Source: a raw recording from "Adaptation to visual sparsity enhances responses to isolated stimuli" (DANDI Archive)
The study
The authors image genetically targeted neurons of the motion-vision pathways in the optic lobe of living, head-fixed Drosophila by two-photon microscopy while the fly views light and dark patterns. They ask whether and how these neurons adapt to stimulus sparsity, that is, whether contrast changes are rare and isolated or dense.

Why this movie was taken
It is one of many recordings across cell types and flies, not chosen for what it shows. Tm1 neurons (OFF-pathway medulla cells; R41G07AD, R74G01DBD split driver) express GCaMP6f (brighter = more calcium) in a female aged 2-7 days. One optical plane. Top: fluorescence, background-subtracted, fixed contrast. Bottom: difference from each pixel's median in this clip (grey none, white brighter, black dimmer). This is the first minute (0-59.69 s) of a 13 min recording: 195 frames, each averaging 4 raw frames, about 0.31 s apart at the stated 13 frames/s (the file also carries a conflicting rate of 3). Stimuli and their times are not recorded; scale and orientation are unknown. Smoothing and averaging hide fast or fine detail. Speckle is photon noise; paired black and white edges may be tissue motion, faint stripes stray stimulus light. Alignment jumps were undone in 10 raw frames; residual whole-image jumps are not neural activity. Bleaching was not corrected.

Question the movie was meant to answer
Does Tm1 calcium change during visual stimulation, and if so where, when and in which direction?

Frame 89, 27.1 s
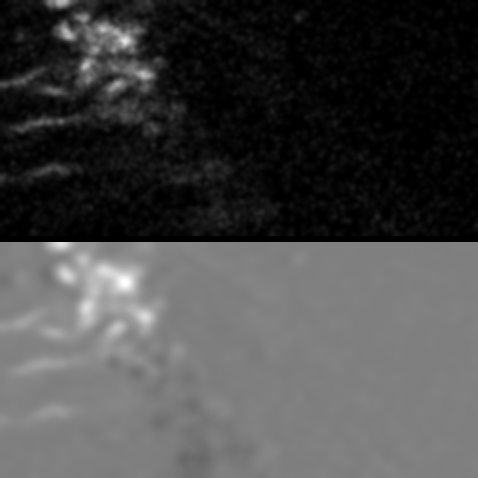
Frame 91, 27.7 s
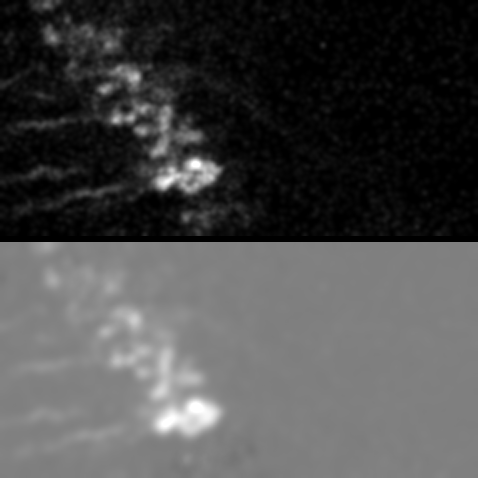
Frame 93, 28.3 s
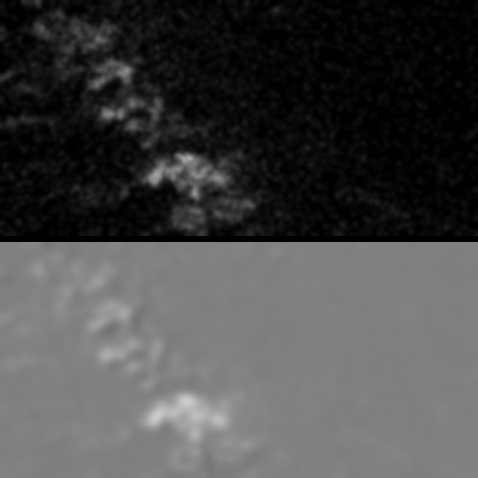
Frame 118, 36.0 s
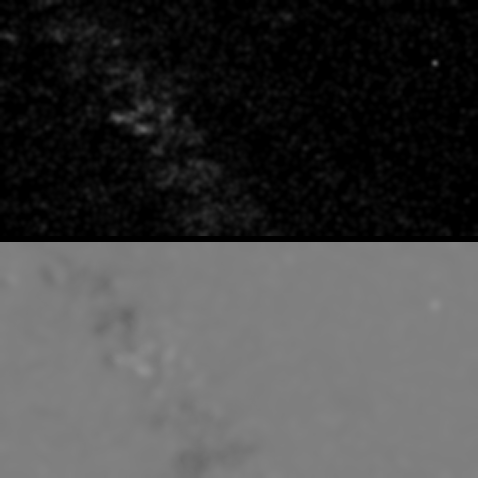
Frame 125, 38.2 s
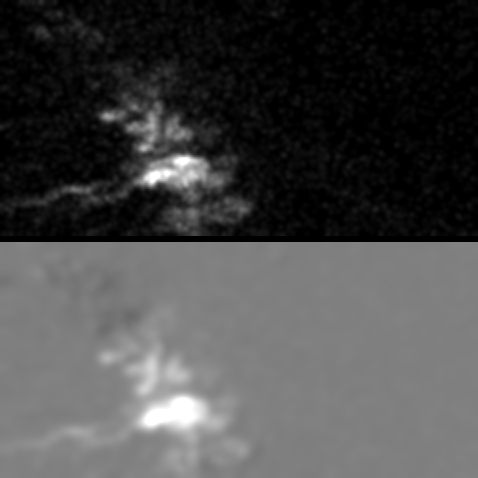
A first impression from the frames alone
One intermediate unit takes its topographic turn in the two slow sweeps but is skipped and lags in the two fast ones. Seen: at 27.7 s and 38.2 s (slow sweeps) this unit is clearly raised together with the lower cluster. At 38.2 s it is raised before the middle ring above it is fully recruited. At 45.2 s (fast sweep) the middle ring and lower cluster are saturated while the unit between them stays dim, and it brightens only at 45.5 s. At 56.6 s it is again only modestly raised between two very strong groups. Inference: a single edge speed along a single axis would keep the recruitment order and only reverse it. A changed rank suggests the fast sweeps move along a different visual axis, oblique to the row. The short 0.5-0.7 s crossing would then be a projection effect rather than a faster stimulus, and this unit would sit off the row's main retinotopic line. The two slow and two fast sweeps could be four motion directions. A small focus change that swaps which processes are in plane is the main alternative.

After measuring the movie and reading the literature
Out-of-turn neuron reveals a second sweep axis
As four waves of activity cross a row of fly visual neurons, one unit takes its turn between its neighbours in two waves, comes late in the third and early in the fourth, as expected if the unrecorded stimulus moved back and forth along two different directions.

The stimulus log, which would settle the cause, does not exist here, and neither 13 Hz traces nor a second pass of the stimulus could be examined. The following rests on the order of activation in four events in one fly, with two other Tm1 flies for comparison.

Tm1 cells tile the visual field in columns, so a moving dark edge should light them one after another. Four such waves cross the row. The first reader noticed one unit that keeps its turn in the first two and not in the last two. That is real: it rises between the ring and the lower cluster in 2 of 2 slow waves and outside both in 2 of 2 fast ones. But it is never skipped, and it lags in only one fast wave; in the other it leads. These signs hold with four latency measures, with and without motion correction, though some differences become very small.

The lead matters. A sluggish, adapted or out-of-focus process would be late or faint in both. Instead the whole row behaves as two reversing pairs: wave 2 reverses wave 1 (-0.98 on 35 tiles), wave 4 reverses wave 3 (-0.91), and orders agree less across pairs (0.71-0.77). The two axes differ by 58 degrees in the image, interval 47 to 73. Could averaging to 0.31 s frames have produced this? In 500 simulations of one axis with two speeds, none gave the mirrored residual observed. Sideways motion matters more: uncorrected, the separation shrinks to 18-43 degrees and the evidence becomes marginal.

Another Tm1 fly (rec_16123671) shows two axes too, but loosely: its first pair reverses at only -0.63 and its interval reaches down to 6 degrees with one estimator. A third (rec_16123924) has all four strong sweeps on one axis, where the same measure finds 1-7 degrees; its weaker events were not ranked. So two of three Tm1 flies, one of them weakly. An Mi1 movie from mid-recording has no waves.

Two stimulus axes are the best reading (about 85%). That the stimulus was a dark edge, that its directions were cardinal, and that its speed was equal so that short crossings are projection, is untested.

The biology is ordinary: Tm1 has local OFF fields to horizontal and vertical bars (PMC8371135), and another laboratory opens T4/T5 recordings with edges in four directions (PMC13211874). The source's abstract does not mention sweep order; its Methods were unavailable. What remains new is only the reconstruction of a missing stimulus in this recording.

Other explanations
(1) Focus change swapping processes in plane. Against: V's lag becomes a lead, and neighbour C's residual also reverses (C -0.79/+0.56, Vr +0.55/-0.53); ring structure correlates 0.93 between frames 148 and 185. For: pattern match in the V region is only 0.44-0.6 between some frames, e.g. 148-91 lies at 0.60-0.84 and 149-185 at 0.71, though different units being active explains this too. No co-label. About 5%.
(2) Lateral motion. Real, and it changes the sizes: unregistered data weaken the two-axis result. But all the V signs survive with and without correction. About 4%.
(3) One axis, two speeds. Simulated and not reproduced (0 of 500 at the observed partial). rec_16123924 shows a real one-axis case: all pairs |rho| 0.94-0.98, axis difference 1-7 deg. About 3%.
(4) Delay or adaptation specific to V. Predicts a lag in both fast sweeps; V leads in one. About 1%.
(5) Different stimuli per pair (bar versus edge, or other speed) on two axes. Not excluded; it changes the speed claim and not the axis claim.

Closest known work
Nearest: PMC8371135 (passages opened): Tm1 has localised OFF receptive fields to both horizontal and vertical dark bars. Same: each Tm1 has a position on two axes, which is all that is needed. Differs: bars and axon terminals, no ranking of columns in sweeps.
PMC13211874 (passages opened): T4/T5 recordings 'always started by showing ON and OFF edges moving into four directions', at 20 deg/s. Same: such an opening probe exists. Differs: other laboratory and cells.
PMC10522332 (passages opened): similar set-up (930 nm, 6-13 Hz, three screens); T4/T5 ROIs typed by light versus dark edges. Differs: not Tm1, no latency map.
PMC5582866 (passages opened): stimulation of single optical columns in T4/T5. Differs: no sweep order.
PMC6797552 (not opened; seen): second optic chiasm anatomy.
Left as new: only the reconstruction of two stimulus axes in this particular log-less recording.

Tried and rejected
Phase correlation to the median image gave shifts up to 31 px driven by activity, so subspace registration replaced it. Two registration runs returned nothing and were simplified. Overlapping 5-px blocks: Pearson -0.84 (sweeps 1-2) and -0.45 (3-4), and no pairwise relation after removing linear position (|r| at most 0.17), which is against the reading as it stands but includes outlier latencies; with 509 of 547 blocks kept, partial -0.60. Block and tile p-values are inflated by spatial correlation and not relied on, and pixel-bootstrap intervals omit timing error. The rec_16123671 kymograph failed. Unit E was silent in sweep 4, unexplained, and left out of the ranking. In rec_16123924 only the four strongest sweeps were ranked; weaker events (near frames 45, 105, 123 and 185) were not, so a second axis there is not ruled out.

